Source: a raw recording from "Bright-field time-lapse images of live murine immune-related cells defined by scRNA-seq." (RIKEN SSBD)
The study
Single live mouse cells were filmed in bright field, then isolated by an automated cell picker and profiled by single-cell RNA sequencing, which gave each cell its type. One set covers three cell lines (T cell, leukemia, hematopoietic progenitor); the other covers primary peripheral blood mononuclear cells (CD4+ T, CD8+ T and B cells).

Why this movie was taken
It is one of many recordings in a collection pairing live-cell images with sequencing-defined types, and was not chosen for any event. It shows one primary CD4+ T cell. Imaging is greyscale transmitted light (Nikon Ti2-E, 20x objective), one focal plane, with no fluorescent marker; brightness is optical contrast and depends on focus. There are 30 frames, 1 min apart, 0 to 29 min. The field is a 32 x 32 µm crop, enlarged 4x from 100 x 100 pixels (0.08 µm per pixel as shown; true sampling 0.32 µm), with one fixed contrast and no frames dropped or averaged. The crop appears to be re-centred on the cell in each frame (inferred), so travel across the dish cannot be read. No treatment, stimulus or control is recorded; medium, temperature and substrate are unknown.

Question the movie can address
What do the cell's outline, size and internal bright-field texture look like over 29 minutes, and do they change?

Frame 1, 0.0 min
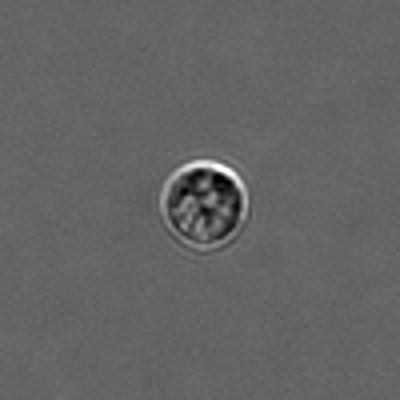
This CD4+ T cell, a helper lymphocyte from mouse blood, is rounded and unpolarised at the start, with no visible leading edge or uropod. Its smooth, nearly circular outline spans about 7 µm. In human blood, freshly isolated T cells average about 209 µm³, equal to a 7.4 µm sphere, and activated ones about 650 µm³, near 11 µm (PMC10225623). This cell therefore has the size of a small resting lymphocyte rather than a blast, although size alone cannot establish activation state.

In such cells a large nucleus with much condensed chromatin fills most of the volume, leaving a thin shell of cytoplasm with a few mitochondria. Beneath the membrane, cortical actin and myosin II keep the cell round under tension. Chemokine or antigen-receptor signals normally break that symmetry: actin polymerises at a front and myosin contracts the rear, so the cell crawls or spreads on an antigen-presenting cell. No stimulus is recorded here, and no neighbouring cell lies in the crop.

The mottled interior probably combines chromatin clumps, nuclear folds and overlying organelles, but without a label these cannot be separated, and focus affects the pattern. The intact, blebless edge gives no sign of death by apoptosis. The movie asks whether this cell holds its shape, size and texture over 29 minutes, or whether its cortex and contents rearrange.

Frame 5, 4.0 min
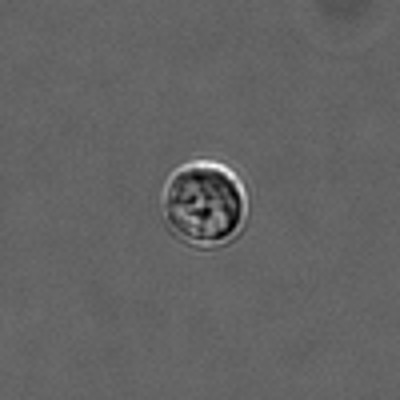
The CD4+ T cell is being carried, or is gliding, across the dish while it stays round and unpolarised. Against the fixed background it moves about 19 µm in 4 min, almost three cell diameters, at roughly 5 µm/min and in much the same direction. Responding naive T cells normally polarise before they migrate (PMC10562802). Passive drift or rolling over the dish floor therefore seems more likely than crawling, although a front hidden beneath the cell cannot be excluded. A cell-sized, defocused object that crosses the crop's edge between 2 and 4 min stays with the background: it is the T cell that moves past it.

Slight flattening at 1 min is gone by 2 min, so it is not evidence of spreading or of a front forming. The cortex probably remains under fairly even actomyosin tension.

The mottling differs from minute to minute, and no patch can be followed confidently. In other cells chromatin usually shifts only a fraction of a micrometre in a minute, so wholesale chromatin remodelling is an unlikely cause. If the cell rolls without slipping, 5 µm/min would turn it by about a quarter turn each minute and present new faces of the nucleus. Movement of mitochondria and vesicles, or small focus changes, could also contribute.

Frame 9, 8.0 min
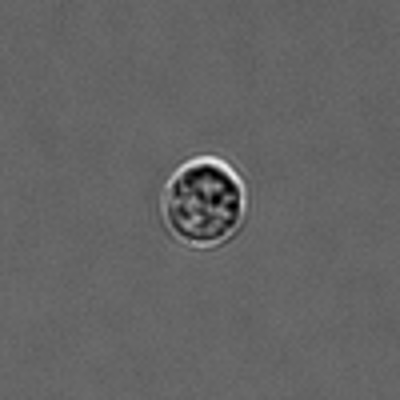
The CD4+ T cell now departs slightly from roundness while it keeps travelling about 5 µm/min, slowing to under 2 µm/min in the last minute. A shoulder interrupts its edge at 5 min, the outline is nearly circular at 6 min, a blunt corner juts from another side at 7 min, and by 8 min one side forms a low, broad dome. Each change is only a few tenths of a micrometre, near the sampling limit, and none stays in place. The corner points sideways and the dome backward relative to the overall path, so neither looks like a front that is driving the movement, and no uropod is established.

Cortical tension may therefore be uneven: local weakening of actomyosin, or brief actin growth, could let the surface bulge before the cortex pulls it back. Alternatively, rolling could turn a fixed bump, perhaps over an irregular nucleus, in and out of profile. One-minute sampling cannot separate these.

The interior mottling still reshuffles each minute, which fits either idea. The brighter rim keeps the same orientation throughout, so it is probably optical rather than polarity. The cell neither swells nor fragments.

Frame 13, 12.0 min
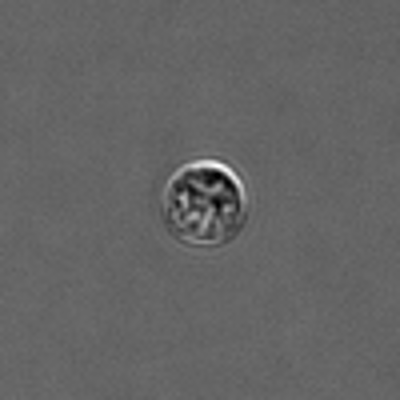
The CD4+ T cell rounds up again after further small distortions, so the dome at 8 min was not the start of polarisation. The cell is slightly oval at 9 min and bears a small bump with a notch beneath it on one flank at 10 min. By 11 min the bump is gone, and the outline stays nearly circular at 12 min, about 6.5 µm across. A cortex that yields locally and is then pulled smooth by myosin would explain this, but so would a fixed bump rolling out of profile. The slightly smaller outline need not mean lost volume, because a slightly uneven cell can look smaller when it turns or rounds.

The cell still travels the same way, about 5 µm/min apart from a near-pause between 9 and 10 min. The bump at the end of that pause lies toward the rear and side of the path, so it does not look like a leading edge; brief snagging on the dish floor is possible but not shown.

The interior keeps rearranging, and at 12 min it includes streaks 1–2 µm long that could be mitochondria or gaps between chromatin clumps. The far rim fades in the same frame, so a shift in focus or cell tilt may have exposed them, and they are not evidence of new structures.

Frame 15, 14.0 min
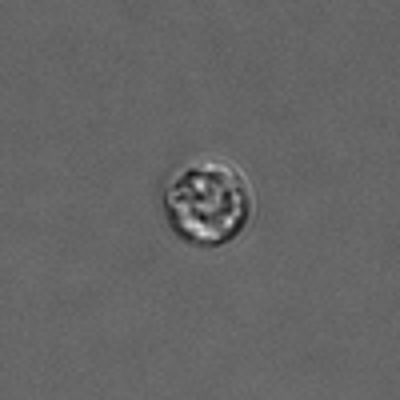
The CD4+ T cell now moves about twice as fast, 9–10 µm/min, and at the same time its height relative to the focal plane probably changes. It remains nearly round and shows no front or uropod, so the acceleration is hard to credit to crawling. A cell lifted slightly from the floor would meet faster fluid, which could explain both changes, but a sloping floor or microscope drift could also alter focus.

Between 13 and 14 min the bright rim nearly vanishes and the opposite edge turns dark, as a transparent cell's edge can when it crosses focus. The outline stays about 6.5–7 µm across, so its slight broadening is not evidence of swelling or spreading.

The streaks seen at 12 min are already broken up at 13 min, which weakens any reading of them as lasting structures. At 14 min a patchy belt surrounds a mottled centre. The belt could be organelle-bearing cytoplasm around the nucleus, but refraction at the cell's margin could produce it too. Focus therefore probably adds to whatever rolling and organelle movement do to the texture in this interval.

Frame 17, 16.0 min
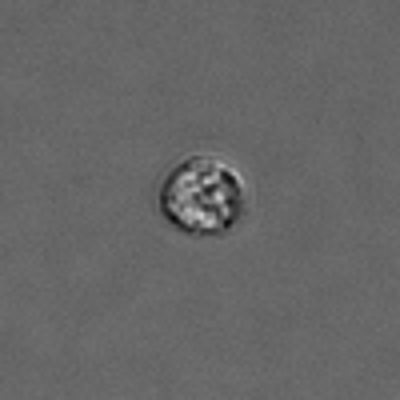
The CD4+ T cell loses its roundness again while it keeps moving at about 10 µm/min. It is still nearly circular at 15 min, but by 16 min one side draws into a blunt corner between two straighter flanks, and the opposite edge looks uneven. The corner points sideways and back relative to the path, and the cell remains about 6.5 µm across without visible elongation or spreading, so this is not the shape of a crawling cell with a front. A single frame cannot rule out an early uropod.

Uneven cortical tension could flatten the flanks and leave the corner between them. A stiff, irregular nucleus pressing on the thin cytoplasm could produce the same profile as the cell turns. Defocus alone changes edge brightness more readily than it makes a corner, although a new focal height could reveal a different contour of an uneven cell.

The belt around the centre at 14 min is broken up by 15 min, so it was probably not a stable ring of cytoplasm. At 16 min larger dark patches lie opposite the corner, but one frame does not establish internal polarity.

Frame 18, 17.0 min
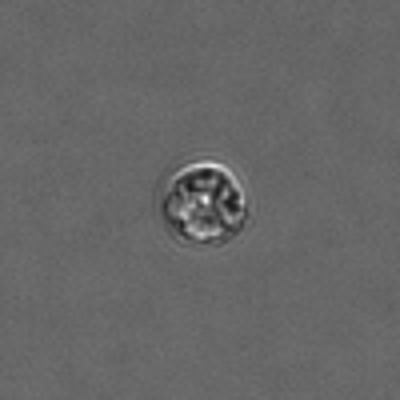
The CD4+ T cell rounds up again within a minute, so the blunt corner at 16 min was not the start of a lasting front or uropod. Half of its outline is now a smooth arc, while the opposite half is faintly scalloped, and its width stays near 6.5–7 µm. A cortex that relaxes locally and is then pulled taut by myosin fits this, but so does a cell that turns its uneven side out of profile.

Its travel slows to about 5 µm in this minute, half the preceding pace, as the bright rim returns along one side only. The cell is probably part of the way back to its earlier height relative to focus, which would fit a cell settling into slower fluid near the floor. Part of the corner's disappearance may therefore be optical.

The dark patches opposite the corner no longer form the same pattern, which weakens any reading of internal polarity. Smooth grey pockets now lie just inside the scalloped edge; they could be organelle-poor cytoplasm beside an indented nucleus, or shallow surface bulges, but one frame cannot decide.

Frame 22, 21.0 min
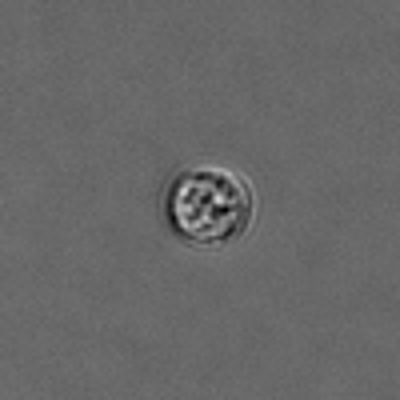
The CD4+ T cell stays round and unpolarised, about 6.5–7 µm across, and its edge irregularities again fail to mature into a front or uropod. The scalloped edge and grey pockets of 17 min are largely gone by 18 min, leaving a slight shoulder on one flank. At 20 min the outline pinches in slightly near one end, then rounds up by 21 min. Such brief changes could reflect local cortical yielding and recoil, or an uneven cell turning.

The cell moves another 26 µm in the same general direction, but unevenly: about 5–6 µm/min until 19 min, then 13 µm in one minute and only 2 µm in the next. Passing contact with the dish floor could interrupt a drifting cell in this way; nothing in its shape shows it starting and stopping a crawl.

The bright rim fades by 19 min while the opposite edge darkens, as at 14 min, so the partial return toward the earlier focal height was short-lived and some texture change is again optical. At 21 min a mottled disc about 5 µm wide sits off-centre, with a smoother crescent along one side. This would suit a nucleus pressed against one flank with cytoplasm pooled opposite, but a diffraction fringe could mimic the crescent. Its absence from the preceding frames argues against a stable polarity axis.

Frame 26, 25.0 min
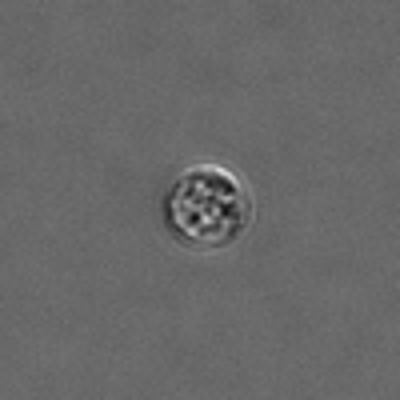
The CD4+ T cell may push out a small surface bulge and take it back within about three minutes, while it covers about 43 µm at 8–15 µm/min. It is nearly round at 22 min, but at 23 min one flank forms a dark, lobed corner about 2 µm across beside a flattened edge. By 24 min only a bump about 1 µm wide remains on that side, and by 25 min the outline is nearly round again, still about 6.5 µm across.

Unlike most earlier distortions, this one stays on the same flank for two frames while it shrinks. The cell moves 11 µm in that minute, so rolling without slip would have carried a fixed bump through about half a turn. A real cortical event is therefore plausible: a small bleb, where membrane lifts off weakened cortex until actin and myosin pull it back, or a brief actin-driven protrusion. In other cells blebs expand for 10–30 s and retract over 1–2 min (PMC4632591), which suits this pace. Refocusing of an uneven cell that slips rather than rolls remains possible.

The recovery argues against apoptotic blebbing, and the cell still establishes no front or uropod. The smooth crescent of 21 min is gone by 22 min, so it was not a lasting pool of cytoplasm.

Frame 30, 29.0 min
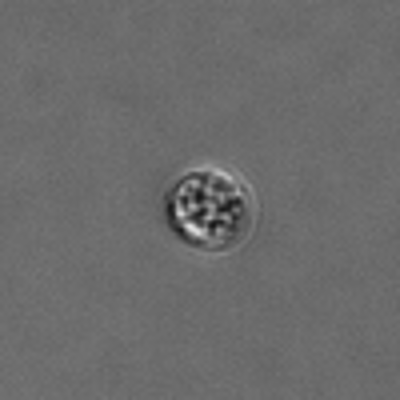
The CD4+ T cell ends small, rounded and unpolarised, about 6.5 µm across, but far from where it began. It moves another 46 µm in these 4 min along an almost straight path, at 7–14 µm/min, without any lasting elongation. Over 29 min it has gone about 206 µm of net distance along a 212 µm path, averaging about 7 µm/min. So straight a course without a stable front suits passive drift or rolling better than the turning walk of a searching lymphocyte, although no flow is recorded.

At 26 min one flank is notched and slightly flattened, and the outline stays faintly uneven through 28 min before it becomes nearly round at 29 min. Such dents suit either a cortex that yields and is pulled smooth or an uneven cell turning.

Streaks up to about 2 µm long appear inside the cell at 28 min and are rearranged by 29 min. Similar elongated patches have come and gone before, so they are not evidence of new internal structures.

The cell neither spreads, divides, swells nor fragments, and forms no lasting front or uropod. That fits a quiescent lymphocyte without an effective polarising cue, but morphology alone cannot prove quiescence or viability.

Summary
A small, rounded CD4+ T cell, held in shape by tension in its actomyosin cortex around a nucleus that fills most of its volume, travels about 206 µm across the dish in 29 min without polarising. Against the fixed background its path is nearly straight (212 µm in all). It averages about 4 µm/min until 12 min and about 9 µm/min afterwards, with pauses. Chemokine or antigen-receptor signals normally give a T cell a front and a uropod, but no stimulus is recorded and neither forms, so passive drift or rolling is more likely than crawling.

From 0 to 4 min the cell stays nearly circular. Its edge then distorts repeatedly and recovers: a dome at 8 min is gone by 11–12 min, a blunt corner at 16 min rounds up by 17 min, and a lobed corner at 23 min shrinks by 24 min and is gone by 25 min. A notch at 26 min precedes a nearly round outline at 29 min. Local cortical yielding and recoil could explain these changes, but so could an uneven cell turning.

The interior pattern changes each minute. Rolling and organelle movement may contribute, but the rim's changes from 12–14 min onward show that focus or cell height matters too. The cell never spreads, divides or fragments.

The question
The movie answers this partly. Outline and size are fairly clear: the cell stays about 6–7 µm across, without sustained swelling or elongation, and its roundness is interrupted by brief, small distortions (8, 16 and 23–24 min; compare 0 and 29 min). Volume cannot be measured from one plane, and the slightly smaller apparent size after 12 min coincides with a change of focus.

Texture is replaced rather than altered in kind: the patches keep the same typical size, near the sampling limit, but their arrangement is no more alike after one minute than between distant frames. The cause is not resolved. The frames therefore do not show that chromatin or organelles reorganised, nor do they establish activation state or viability.

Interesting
1. The cell travels far and straight while staying round, and the faster phase begins at 12–14 min as its edge goes out of focus; it slows again at 16–17 min as the rim partly returns. A cell lifting into faster fluid and settling again would link these, but confidence in that link is low. Confidence in the movement itself is high; three other T cells move in the same general direction by very different amounts (about 27 to 185 µm), which favours a passive cause. Inert beads tracked beside the cells, with focal stacks, would test drift against crawling.

2. The cell's edge deforms and recovers within 1–3 minutes. At 23–24 min the bulge stays on one flank as it shrinks, which could be a small bleb; confidence is low to moderate, since rolling and refocusing can mimic such changes. Faster three-dimensional imaging of membrane and F-actin, with and without myosin II inhibition, would test it.

3. The internal pattern turns over within a minute. Another CD4+ T cell from the same plate shows the same turnover even while it moves mostly less than 2 µm/min, so rolling along the floor is not needed to explain it; rotation in place, organelle motion or small focus changes could do it. Confidence is moderate that turnover is real and low as to its cause. Nuclear and mitochondrial dyes, with focal stacks every few seconds, would separate these.

